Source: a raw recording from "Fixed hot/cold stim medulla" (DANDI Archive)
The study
The authors image live larval zebrafish by two-photon microscopy while the water flowing past them is warmed and cooled, to ask how neurons of the medulla represent hot and cold.

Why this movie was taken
It is one of many recordings. Optical planes through the hindbrain were recorded one after another, each during its own run of the same temperature sequence. This is plane index 3 of fish 88 (6 days post fertilisation, nac -/-; Elavl3-H2B:GCaMP6s), aimed at the medulla; neighbouring regions may be in view. The indicator is in neuronal nuclei: each small spot is a nucleus, brighter when its neuron is active. One grey panel, 171 frames, each a 6.3 s average, 0-1068 s; pixels 0.893 µm. Approximate temperatures: 24.6 °C to 26 s; 18.5 at 77 s; 25.0 at 101 s; 24.0 at 136 s; 30.7 at 160 s; 28.5 at 194 s; 33.4 at 215 s; about 32 from 253 to 318 s; 18.1 from 416 to 497 s; 25 from 541 to 626 s; 32 from 660 to 733 s; 25 from 810 to 865 s; 18 from 923 to 970 s; 28.9 at 1022 s; 25.0 at 1051 s; 29.7 at 1068 s. Averaging hides fast events; speckle is photon noise; focus may drift; motion and bleaching are uncorrected; contrast is fixed, gamma 0.75; orientation may be rotated or mirrored.

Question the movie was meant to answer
Does nuclear calcium signal change with water temperature in this plane, and if so in which cells and when?

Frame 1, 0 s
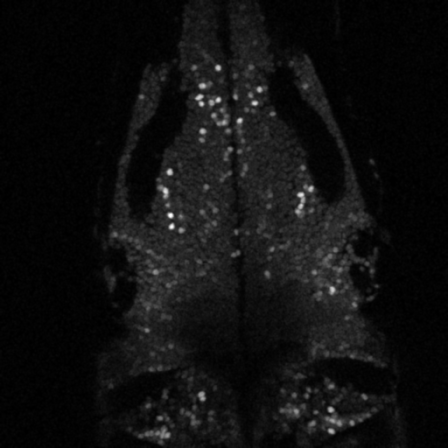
This is the hindbrain of a six-day-old zebrafish larva, with the medulla narrowing toward what is probably the spinal cord at one end and probably cerebellar or midbrain tissue at the other. Neurons pack both sides of the midline. Because H2B-GCaMP6s is confined to nuclei, axons and dendrites stay dark, so the elongated gaps flanking the medulla may be neuropil, although fluid-filled spaces are possible.

From other work in larval zebrafish, trigeminal and other somatosensory neurons carry temperature signals into the hindbrain, where circuits turn absolute temperature and its rate of change into swimming and turning. Firing admits calcium, which reaches the nucleus and brightens the indicator with a lag of seconds, so sustained activity shows better here than single spikes. The coming warm and cold steps test which neurons prefer heat, cold or change.

At about 24.6 °C, before the first cooling, most medullary neurons are dim and a minority bright. These form paramedian groups in the caudal medulla and a short lateral column on each side; others are scattered rostrally. The rough left-right pairing suggests matched cell classes. They may be tonically active, thermally or for posture and motor control, but strong expression or a response to scan onset could look the same; one frame cannot link them to temperature.

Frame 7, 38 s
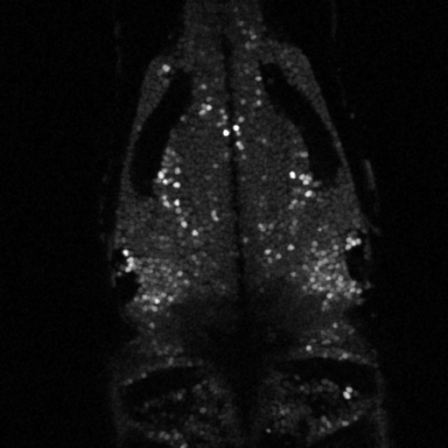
Dense groups of neurons on both sides of the rostrolateral hindbrain, and cells at the edges of the adjacent dark spaces, become more active as the water starts to cool at about 26 s. Their nuclei are only modestly bright at 19 s, rise at about 25 s and keep brightening to 38 s. Anatomy is nearly steady by then, so focus drift is an unlikely explanation. The near-symmetrical rise suggests a shared input, probably cold-sensitive somatosensory drive, although an early response to falling temperature, arousal or a motor response would also fit. Only repeated coolings can separate these.

The paramedian pair and most of the lateral columns stay bright from 19 s, before and during early cooling, so their activity looks ongoing rather than cold-evoked.

The brain shifted, probably in depth, during the first 13–19 s. The bright cells noted at 0 s therefore cannot serve as a baseline, and the apparent dimming of the caudal medullary groups cannot be read as silencing.

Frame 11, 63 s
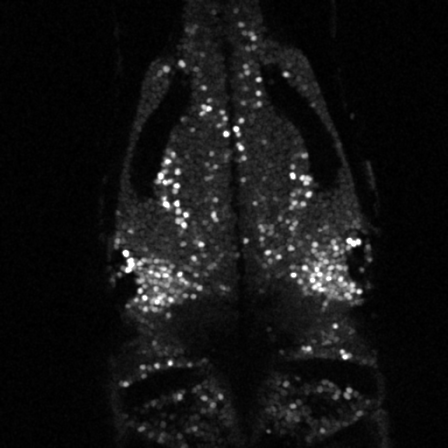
Cooling-related activity strengthens and spreads as the water keeps falling, to roughly 20 °C by 63 s if the ramp is even. Neurons in both rostrolateral groups brighten progressively from 38 s, with more nuclei joining on each side, as expected if cold-sensitive drive is building. Slow build-up of nuclear calcium would also give a ramp, so the signal could follow either absolute cold or the rate of cooling.

The lateral columns gain active members, most clearly on one side from 44 to 50 s, and brighten further. This corrects my earlier reading: their activity began before cooling but also rises during it. The brightest paramedian pair changes little.

Between 57 and 63 s, recruitment widens to scattered medullary cells, caudal nuclei beside the elongated gaps, and cells in the probable cerebellar or midbrain tissue. This late step could reflect a colder threshold, arousal or a motor response; a small depth shift could contribute. One medullary nucleus fades by 50 s, so the response is not uniform.

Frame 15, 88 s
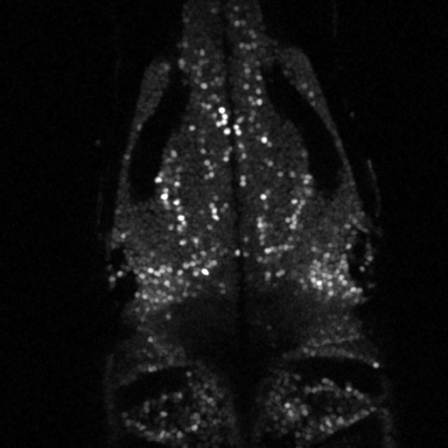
The cold-recruited populations pass their peak and fall as the water turns from its 18.5 °C minimum at 77 s toward warmer. Both rostrolateral groups stay strong through 75 s, weaken at 82 s and are clearly dimmer by 88 s, as are many lateral-column neurons. At 88 s the water is probably near 21–22 °C, still colder than at the start, so falling activity hints that these cells follow cooling rate as well as absolute cold, or adapt.

Other neurons peak around the turn. A medullary nucleus beside the midline brightens sharply at 82 s, and a transverse row becomes clear from 75 s, is strongest at 82 s and is still bright at 88 s. Tissue outlines at 88 s closely match those at 6–12 s, when the row was dim at 24.6 °C, so its rise is activity rather than refocusing. It could be a late cold response, a response to the turn or an accompaniment of movement.

A caudal paramedian cluster also grows by 88 s, but it was about as bright at 6 s. A gradual depth shift bringing it back into focus is therefore a likelier explanation than recruitment by temperature.

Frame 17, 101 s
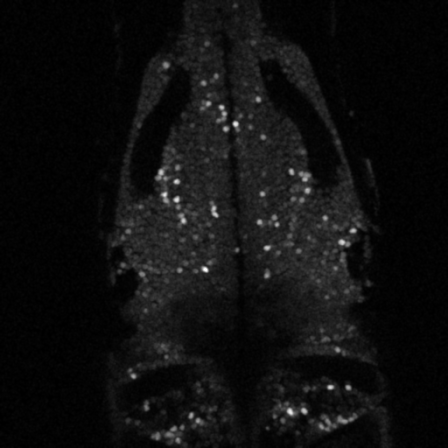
Cold-recruited activity collapses as the water warms through roughly 23 °C at 94 s, if the ramp is even, to 25 °C at 101 s. Both rostrolateral groups fall sharply by 94 s and are nearly dark at 101 s. Tissue outlines then match those of 19–31 s, when these groups were brighter at almost the same temperature, so loss of drive rather than loss of focus explains the fall. Part of it is probably slow calcium clearance after firing has already stopped.

The transverse row fades too, which weakens the idea that it responds to warming; a late cold or movement-linked transient fits better. The caudal paramedian cluster dims as the earlier focal plane returns, so its loss need not be silencing.

A few nuclei move the other way between 94 and 101 s: cells at the caudal end of each lateral column, beside the elongated gaps, and others beside one rostral dark space. They become no brighter than at 19–31 s, before the cold, so they have probably only come back into focus and are poor candidates for warming-responsive neurons. A small medullary trio is a better one. The brightest paramedian pair persists, apparently little affected by temperature.

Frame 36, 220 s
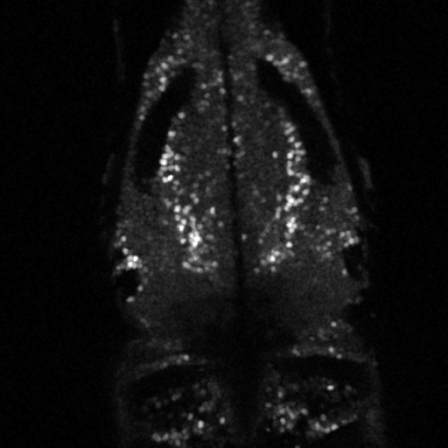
Heat now drives a large, nearly symmetrical population in the medulla. Cells beside the rostral dark spaces lead, brightening by 214 s as the water nears 33 °C; within the next 6 s both lateral columns brighten strongly from beside the elongated gaps to their inward-curving rostral ends, while most medial medulla stays dim. So abrupt a step suggests a steep threshold, although nuclei blur slightly at 220 s, so escape-related motor drive could contribute. The first warming, to 30.7 °C, was at least as fast and larger, yet by 163 s only a few rostral column cells had brightened clearly, fading by 201 s. This favours dependence on absolute heat above roughly 31 °C over rate alone.

A different event followed the first cold pulse. At 107 s, near 25 °C, a compact cluster at the rostral end of one column lit up with a weaker row opposite, and faded by 126 s. This fits a brief response to warming or to release from cold.

At 132 s, neurons brightened for a single 6 s frame in the rostrolateral groups, medulla and gap flanks together, subsiding by 144 s. That is more like arousal or movement than cold preference, though the rostrolateral groups had already crept up slightly as the water cooled to 24 °C. The gap-flank cells were also bright at 119–126 s near 24 °C, after a depth shift, so their brightness is not specific to heat.

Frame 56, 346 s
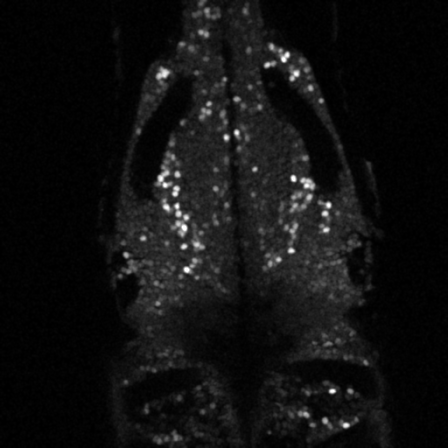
The heat-driven neurons keep firing through the hold at about 32 °C. Both lateral columns remain bright from 239 to 327 s, supporting a sustained response to absolute heat over one to warming rate alone, although slow calcium clearance and a persistent motor or arousal state could contribute. Cells flanking the rostral dark spaces are weaker by 283 s, so this group may adapt faster. Nuclei smear at 264 s, suggesting the larva moved, probably in a struggle. The columns outlast it, so one movement does not explain their activity.

By 346 s, about half a minute into cooling and probably near 28 °C, the columns thin. The caudal limb beside one elongated gap dims most, as expected if heat drive is falling. A paired paramedian set and cells in the narrowing caudal medulla brighten, and rostrolateral tissue rises faintly on both sides. Such a rise while the water is still warm would favour sensitivity to cooling rate, but tissue texture also changes after 327 s, so a depth shift may contribute.

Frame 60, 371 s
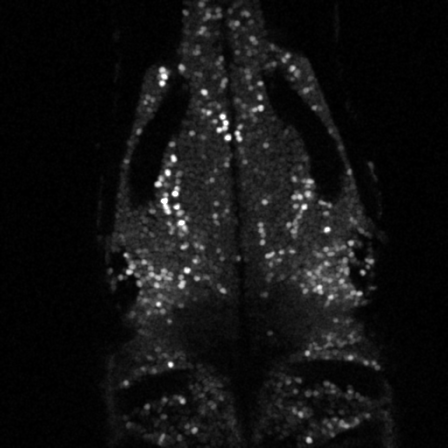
Cooling now re-engages the rostrolateral neurons on both sides, repeating their response to the first cooling. They brighten from 352 s, and by 364–371 s dense groups are active in both rostrolateral regions and beside the adjacent dark spaces. If the ramp is even, the water is only near 24–25 °C at 371 s. These regions were nearly dark at 25 °C during warming at 101 s, so direction of change, or contrast with the preceding heat, probably matters as well as absolute cold.

The heat-driven columns lose members, especially along their inward-curving rostral ends after 352 s, consistent with falling heat drive. Many caudal column cells stay bright, probably too long for slow calcium clearance alone; mixed heat and cooling input or tonic activity would fit.

The caudal paramedian cluster gains bright cells by 364–371 s, as it did late in the first cooling. However, tissue outlines have shifted again in the direction seen at 88 s, and the same cluster was bright in the first seconds at 24.6 °C, so refocusing probably accounts for much of its gain. Changing nuclear patterns in the medulla and the probable midbrain or cerebellar tissue make other single-cell gains and losses uncertain.

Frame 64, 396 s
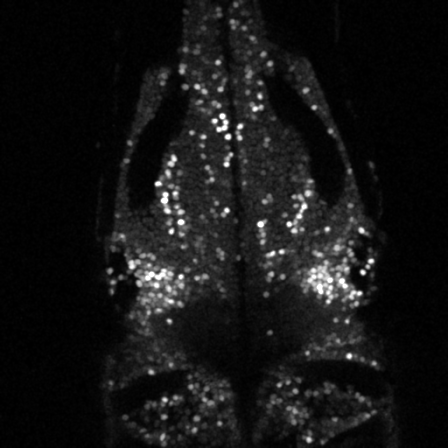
The rostrolateral neurons are now the dominant cold-driven population. Both groups brighten and fill in steadily from 371 to 396 s as the water falls to probably about 21 °C, with neighbouring nuclei joining on each side. Under a roughly constant cooling rate, this growth suits increasing absolute cold, but slow calcium accumulation or graded thresholds could add to it. Direction sensitivity is still needed to explain their early onset near 25 °C.

A second set joins later: one medullary cell medial to a lateral column and another at that column's rostral end brighten sharply at 383 s, a short transverse row near them is already visible, and cells beside the midline follow by 390–396 s. These could have colder thresholds or follow motor state.

Flank cells at the caudal ends of both elongated gaps fade gradually. Lost heat drive could explain this, but similar cells were bright near 24 °C at 119–126 s when the tissue outlines were different, so a change of focus is at least as likely. Both lateral columns stay bright, so at least some members are not purely heat-driven. Changed nuclear patterns in the probable midbrain or cerebellum suggest continuing depth drift, making isolated gains less secure than the paired responses.

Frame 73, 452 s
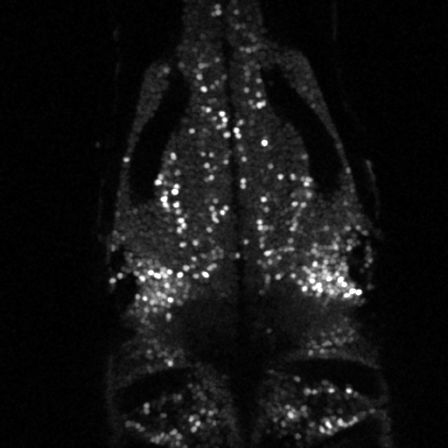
The rostrolateral neurons keep responding after the water stops cooling, which shows that absolute cold contributes as well as cooling rate. Both groups stay strong through 427 s, past arrival at about 18 °C at 416 s, and remain bright at 452 s. They thin a little by then, as expected if a rate-driven component or adaptation is fading.

Medullary recruitment continues around the minimum. A cell beside the midline brightens by 415 s, and a more lateral cell brightens by 427 s and holds to 452 s. A transverse row running medially from one rostrolateral group, and a shorter one opposite, were already visible before 396 s; they strengthen through 415 s, peak at about 421–440 s and persist, slightly weaker, at 452 s. If these are the rows seen in the first cooling, a cold response growing toward the minimum becomes likelier than a one-off movement signal.

One lateral column fades at its rostral end between 433 and 452 s while its partner holds better. Nuclear patterns in the probable midbrain or cerebellum also change from 440 s, so depth drift could explain that asymmetry and part of the rostrolateral thinning.

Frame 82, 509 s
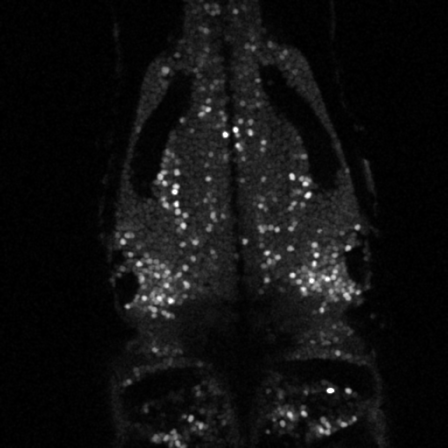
The rostrolateral neurons sustain their activity through nearly the whole hold at about 18 °C, then start to shut down once warming begins. Both groups remain densely active at 490 s, more than a minute after cooling stopped, confirming a strong absolute-cold component. They are slightly weaker at 503 s and clearly dimmer at 509 s, when the water is probably still near 20 °C. Because outlines are nearly steady from 490 s, lost drive is likelier than refocusing. A fall at a temperature that was recruiting them during cooling suggests that warming suppresses them, as in the first cycle.

Medullary activity declines earlier, during constant cold: the transverse row, an isolated lateral cell and much of the caudal paramedian cluster fade by 477 s. Adaptation would fit, but changing rostral tissue points to depth drift then. One midline cell peaks at 465–477 s and fades, perhaps with motor state.

Cells at the caudal end of the previously faded column are bright again by 471 s, favouring drift for that asymmetry. Both columns retain active cells throughout the cold.

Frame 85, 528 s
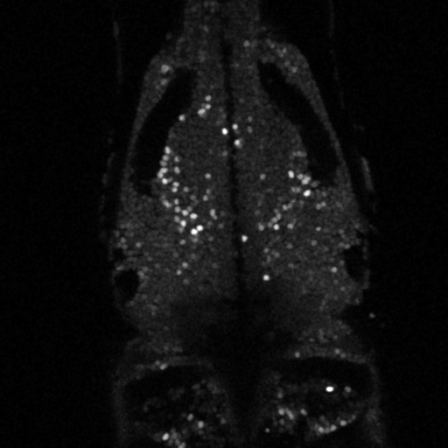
Warming shuts off the cold-driven rostrolateral neurons and re-engages part of the lateral columns. Both rostrolateral groups drop steeply by 515 s and lose almost all bright nuclei by 528 s, while their tissue stays in view. If the ramp is even, the water is only about 21–23 °C, a range in which these cells were gaining activity during cooling. Outlines at 515–521 s closely match those at 44–57 s, when the groups were more than twice as bright at similar temperatures while cooling, so focus cannot explain the difference. This repeats the first cycle and supports suppression, or loss of drive, by rising temperature; slow calcium clearance means firing probably fell even earlier.

From 521 s, cells at the inward-curving rostral end of one column brighten, and a weaker diagonal row appears opposite, in the same places as the brief cluster at 107 s after the first cold pulse. Some column cells therefore probably respond to warming itself or to release from cold inhibition, so my threshold of roughly 31 °C cannot describe the whole column. Two medullary cells near the midline also brighten.

Scattered caudal medullary cells fade, but a slight tissue shift makes single-cell changes less certain.

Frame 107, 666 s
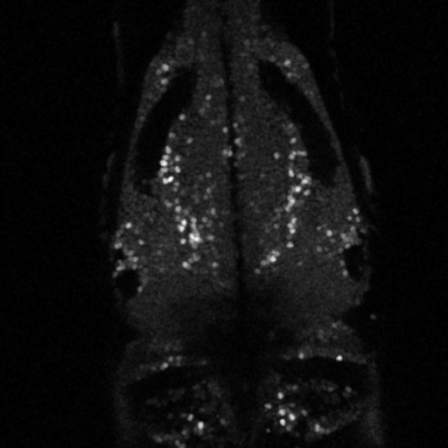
Heat re-engages the lateral columns and the cells beside the rostral dark spaces on both sides, repeating the first hot response. At 641 s, with the water probably near 28 °C, the columns have barely changed since 622 s. By 666 s, just after the water reached 32 °C, both are densely active along their inward-curving rostral ends. Outlines match those at 144–151 s, when the same regions were clearly dimmer at 26–28 °C, so recruitment rather than refocusing explains this. The 18 to 25 °C warming recruited only part of this population, so absolute heat matters for most of it, though slow nuclear calcium could delay the rise.

During the 25 °C hold the rostrolateral cold cells stay quiet. Scattered medullary cells flash together at 553 s for a single 6 s frame, as at 132 s, which suits arousal or movement better than temperature. Nuclear patterns between 553 and 597 s differ, then at 622 s again resemble those at 528 s, so depth shifts probably explain many other scattered changes. The column end that brightened by 528 s is weaker at 622 s and not revived by 641 s, when outlines match 528 s, which favours release from cold over warming rate alone.

Caudal paramedian cells dim by 666 s, but they have followed tissue outlines throughout, so a change of focus is likelier than inhibition by heat. A one-sided cluster near the probable cerebellum grows from about 597 s, is very bright at 622 s and has nearly gone by 641 s; its onset at steady 25 °C suggests a non-thermal cause.

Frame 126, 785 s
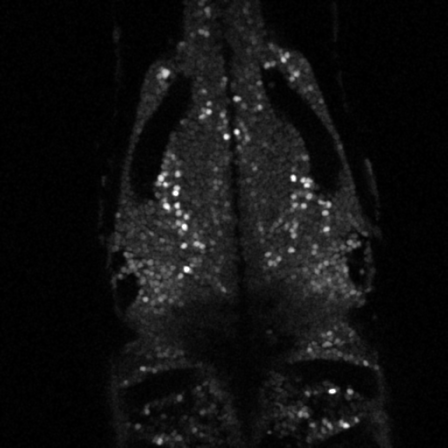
The heat-driven columns fire through the whole second hold at 32 °C and then weaken as cooling begins, repeating the first cycle. Both stay dense to 748 s, but by 766 s, near 29 °C if the ramp is even, their inward-curving rostral ends dim, and by 785 s they have thinned to fewer, dimmer cells, more on one side than the other. A subset near the rostral ends of the elongated gaps stays bright, again suggesting mixed or tonic input. Cells beside the rostral dark spaces remain active to about 729 s and fall from 741 s, with the start of cooling, so the faster adaptation suspected in the first hold is not repeated clearly here.

A midline pair brightens at 766 s, and a caudal paramedian group and many rostrolateral cells on both sides follow by 785 s, near 27 °C. The early rostrolateral return favours sensitivity to falling temperature or release from heat inhibition. However, tissue outlines and texture also change by 785 s, as they did in the previous cooling. Depth may therefore shift with temperature, so repetition alone cannot exclude a focus contribution to these gains and losses, especially the paramedian one.

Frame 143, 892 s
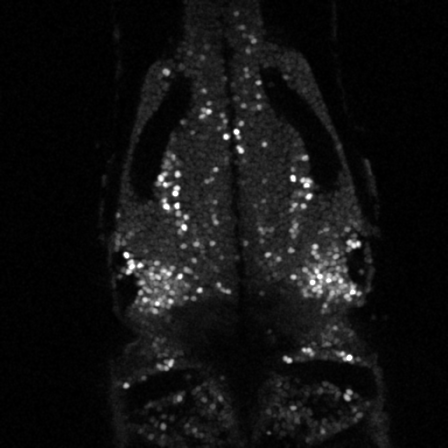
Renewed cooling re-engages the rostrolateral neurons, and the pause before it separates cooling rate from temperature. Their response to the fall from 32 °C is modest, about a third of the earlier cold peak. It holds to 842 s, some 30 s after the water settles at 25 °C, then drops on both sides within one frame by 848 s while tissue outlines barely change. They rise again from 867–873 s, first more clearly on one side, and both groups are densely active by 892 s, near 22 °C if the ramp is even. This rise, decay and return favours a transient response to falling temperature, with the strong growth below 25 °C adding the absolute-cold component seen earlier. The sudden drop could also mark a change of internal state.

Flank cells at the caudal ends of the elongated gaps fade abruptly at 810–823 s, together with a step in tissue outlines. Similar cells were bright through the earlier 25 °C hold, so loss of focus fits better than loss of heat drive. The caudal column cells stay active throughout, probably tonic or mixed. A caudal midline cluster is brightest over the same interval, and it too follows the depth shift.

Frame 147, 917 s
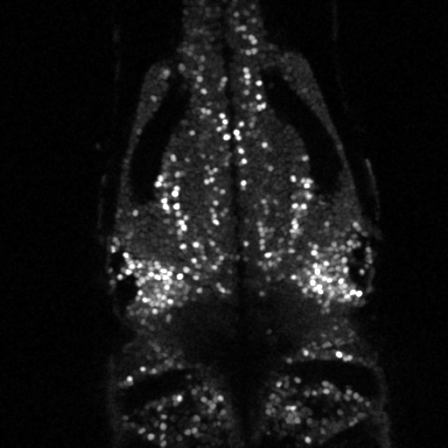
Deepening cold now recruits a broader medullary network beyond the rostrolateral neurons, as the water falls from about 22 to 19 °C if the ramp is even. Both rostrolateral groups stay densely active. The main gain is in paramedian chains on both sides of the medulla, in cells near the rostrolateral groups, and in the narrowing caudal medulla. Many rise stepwise from 898 s: a midline cell goes from nearly silent to bright by 917 s without moving, which suits graded recruitment better than one movement or refocusing.

Medullary recruitment also widened near 20–22 °C in both earlier coolings, although the second had started from 32 °C and taken longer to get there. Absolute cold therefore probably matters more than time since cooling began, though arousal or motor drive could still contribute.

The lateral columns largely persist. Cells beside the rostral dark spaces and in the probable midbrain change pattern from 911 s, so depth drift may explain some gains there.

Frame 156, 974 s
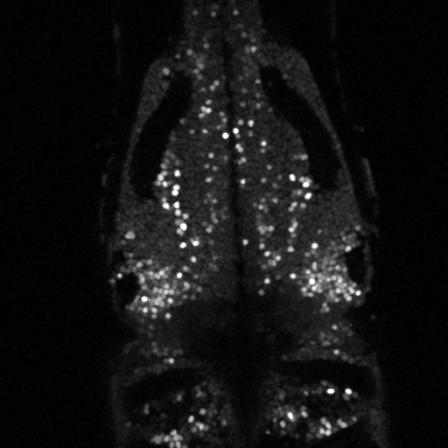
The rostrolateral neurons respond most strongly as the water reaches 18 °C, then partly adapt while it stays cold. Both groups fill in to 930–936 s and thin by 942–955 s, losing roughly a fifth to a quarter of their signal on each side. Outlines barely change between 942 and 955 s and neighbouring caudal column cells stay bright, so lost drive is likelier than refocusing. Many remain active at 974 s, again showing a sustained absolute-cold component. Warming has barely begun by then, so the decline is not yet its effect.

The medullary recruits behave more transiently. The transverse row is complete by 930–936 s, its third appearance near the coldest water, which favours a repeatable cold response over chance movement. It weakens by 955 s and has broken up by 967 s; the paramedian chain opposite holds until 955 s, then fades. Adaptation is plausible, but the rostral dark spaces and probable midbrain change shape between 955 and 967 s, so a depth shift probably contributes to these later losses and to the new midbrain clusters.

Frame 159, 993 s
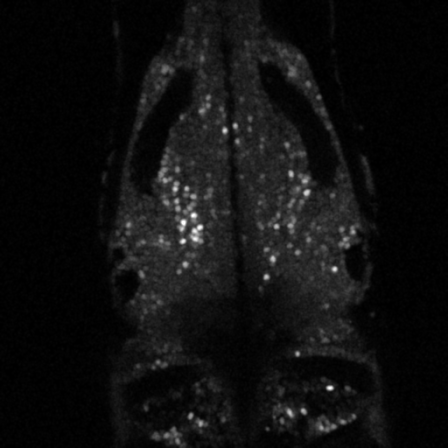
Warming shuts down the rostrolateral cold population for the third time. Both groups are still dense at 974 s, dimmer by 980 s (about 20 °C if the ramp is even), mostly gone by 986 s and nearly silent at 993 s, near 24 °C. The tissue moves slightly by 986 s, but its outlines still match those at 490–509 s, when the groups were dense at 18–20 °C, so lost drive explains most of the fall. Because nuclear calcium clears slowly, firing probably dropped almost as soon as warming began. These cells were densely active near 22 °C during cooling, again showing that direction matters as well as absolute cold. Paramedian and caudal medullary recruits fade alongside them.

As cold drive falls, cells at the inward-curving rostral end of one lateral column switch on, starting at 986 s and forming a bright cluster by 993 s, with a weaker row opposite. This is the third such appearance, after 107 s and 528 s, each time on leaving the cold and well below 31 °C, supporting a response to warming or release from cold. Flank cells outside the elongated gaps also brighten on both sides, but altered outlines at 993 s suggest that a depth shift accounts for them.

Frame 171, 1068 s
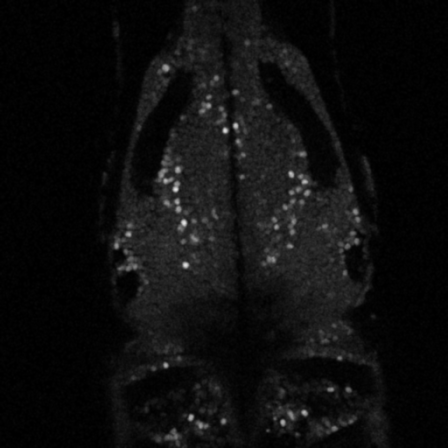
The column's rostral cluster behaves more like a rebound after cold than a warming detector. It shrinks by 1005 s while the water is still warming at its fastest, about 0.36 °C/s, and is gone by 1030 s. The last rewarming, from 25 °C at 1051 s to 29.7 °C at 1068 s, is gentler than that but steeper than the warming that lit the cluster at 528 s. It leaves only a few dim cells there, although outlines again resemble those at 993 s. Slow nuclear calcium could hide a late rise.

The rostrolateral neurons stay mostly quiet as the water falls from 28.9 to 25 °C, at a rate like earlier coolings. Rate alone is therefore insufficient; depth of cold, duration or thermal history must matter. One cell beside the midline brightens by 1030 s and fades by 1055 s, consistent with a brief cooling response.

The caudal columns are thin at 1030–1043 s and refill by 1049–1055 s, when the water is at its coolest, so this change follows shifting tissue outlines rather than warmth. Cells beside the rostral dark spaces brighten by 1068 s as the water warms, but because depth is still changing this gain is less secure than the repeated cold responses.

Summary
Temperature signals reach the larval hindbrain through somatosensory pathways, and neuronal firing appears here, slowed, as nuclear calcium. Two largely separate, bilateral populations dominate this plane. Rostrolateral neurons brighten in all three coolings to 18 °C (25–75, 352–427 and 867–936 s) and, more weakly, as 32 °C falls to 25 °C. They sustain much of their activity at 18 °C, then fall steeply on warming (88–101, 503–528 and 980–993 s). Lateral medullary columns, most clearly their rostral ends, respond to heat. They are densely active by 220 s and again by 666 s, persist through both holds near 32 °C and thin as cooling begins. Some cells in the columns stay active in the cold, so they are probably mixed or tonic. Cells beside the rostral dark spaces brighten in both deep cold and heat, perhaps as different cells. Deep cold adds midline, paramedian and transversely arranged medullary cells, most of which fade sooner. Together the populations probably encode absolute temperature, its direction of change and recent history, although no behaviour was recorded to show how these signals are used.

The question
Yes, at population level; only partly for individual cells. Rostrolateral neurons are dense at 452 and 892 s but nearly silent at 220 and 1068 s, three deep coolings repeat this, and a neighbouring plane of the same larva shows the same pattern. Lateral columns are densest at 220 s and again at 666 s. Rostrolateral decay during the 25 °C hold (842–848 s) and return by 892 s suggest that cooling itself matters, while persistence at 452–490 s shows an absolute-cold component. Depth is the main limit: tissue outlines shift after warming and back after cooling. Frames with matching outlines still show the rostrolateral and rostral-column responses, so those are neural. Cells flanking the elongated gaps, the caudal paramedian cluster and much of the caudal-column change follow the outlines better than temperature. Slow nuclear calcium blurs thresholds, and brief widespread flashes, as at 132 s, may reflect movement or arousal.

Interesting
1. Rostrolateral activity depends on direction: near 21–22 °C these cells are less than half as active during warming (515–521 and 986 s) as during cooling (44–57 s), with matching tissue outlines. Slow calcium clearance would bias the other way. Warming may inhibit them, or they may follow cooling rate. I am confident of the difference, not its cause. Test matched up and down ramps at several rates, with volumetric imaging and a faster cytosolic indicator.

2. Cells at the rostral end of one column switch on as cold ends, at 107, 528 and 993 s, with a weaker response opposite, and fade within about half a minute. This could be rebound from cold inhibition. Confidence is moderate: the cluster is dim at 641 and 1068 s, when water is warming and outlines match, but cell identity across cycles is unproven. Vary cold depth and duration, and silence the rostrolateral neurons during cold.

3. Transverse medullary rows strengthen toward the coldest water in all three main coolings, peaking near 82, 427 and 930 s. They could be a deep-cold alarm or a motor-related class. Confidence is moderate; focus affects how completely they show, but they are much dimmer at 24–25 °C with matching outlines. Image them with tail recording, with and without paralysis, then map their inputs.

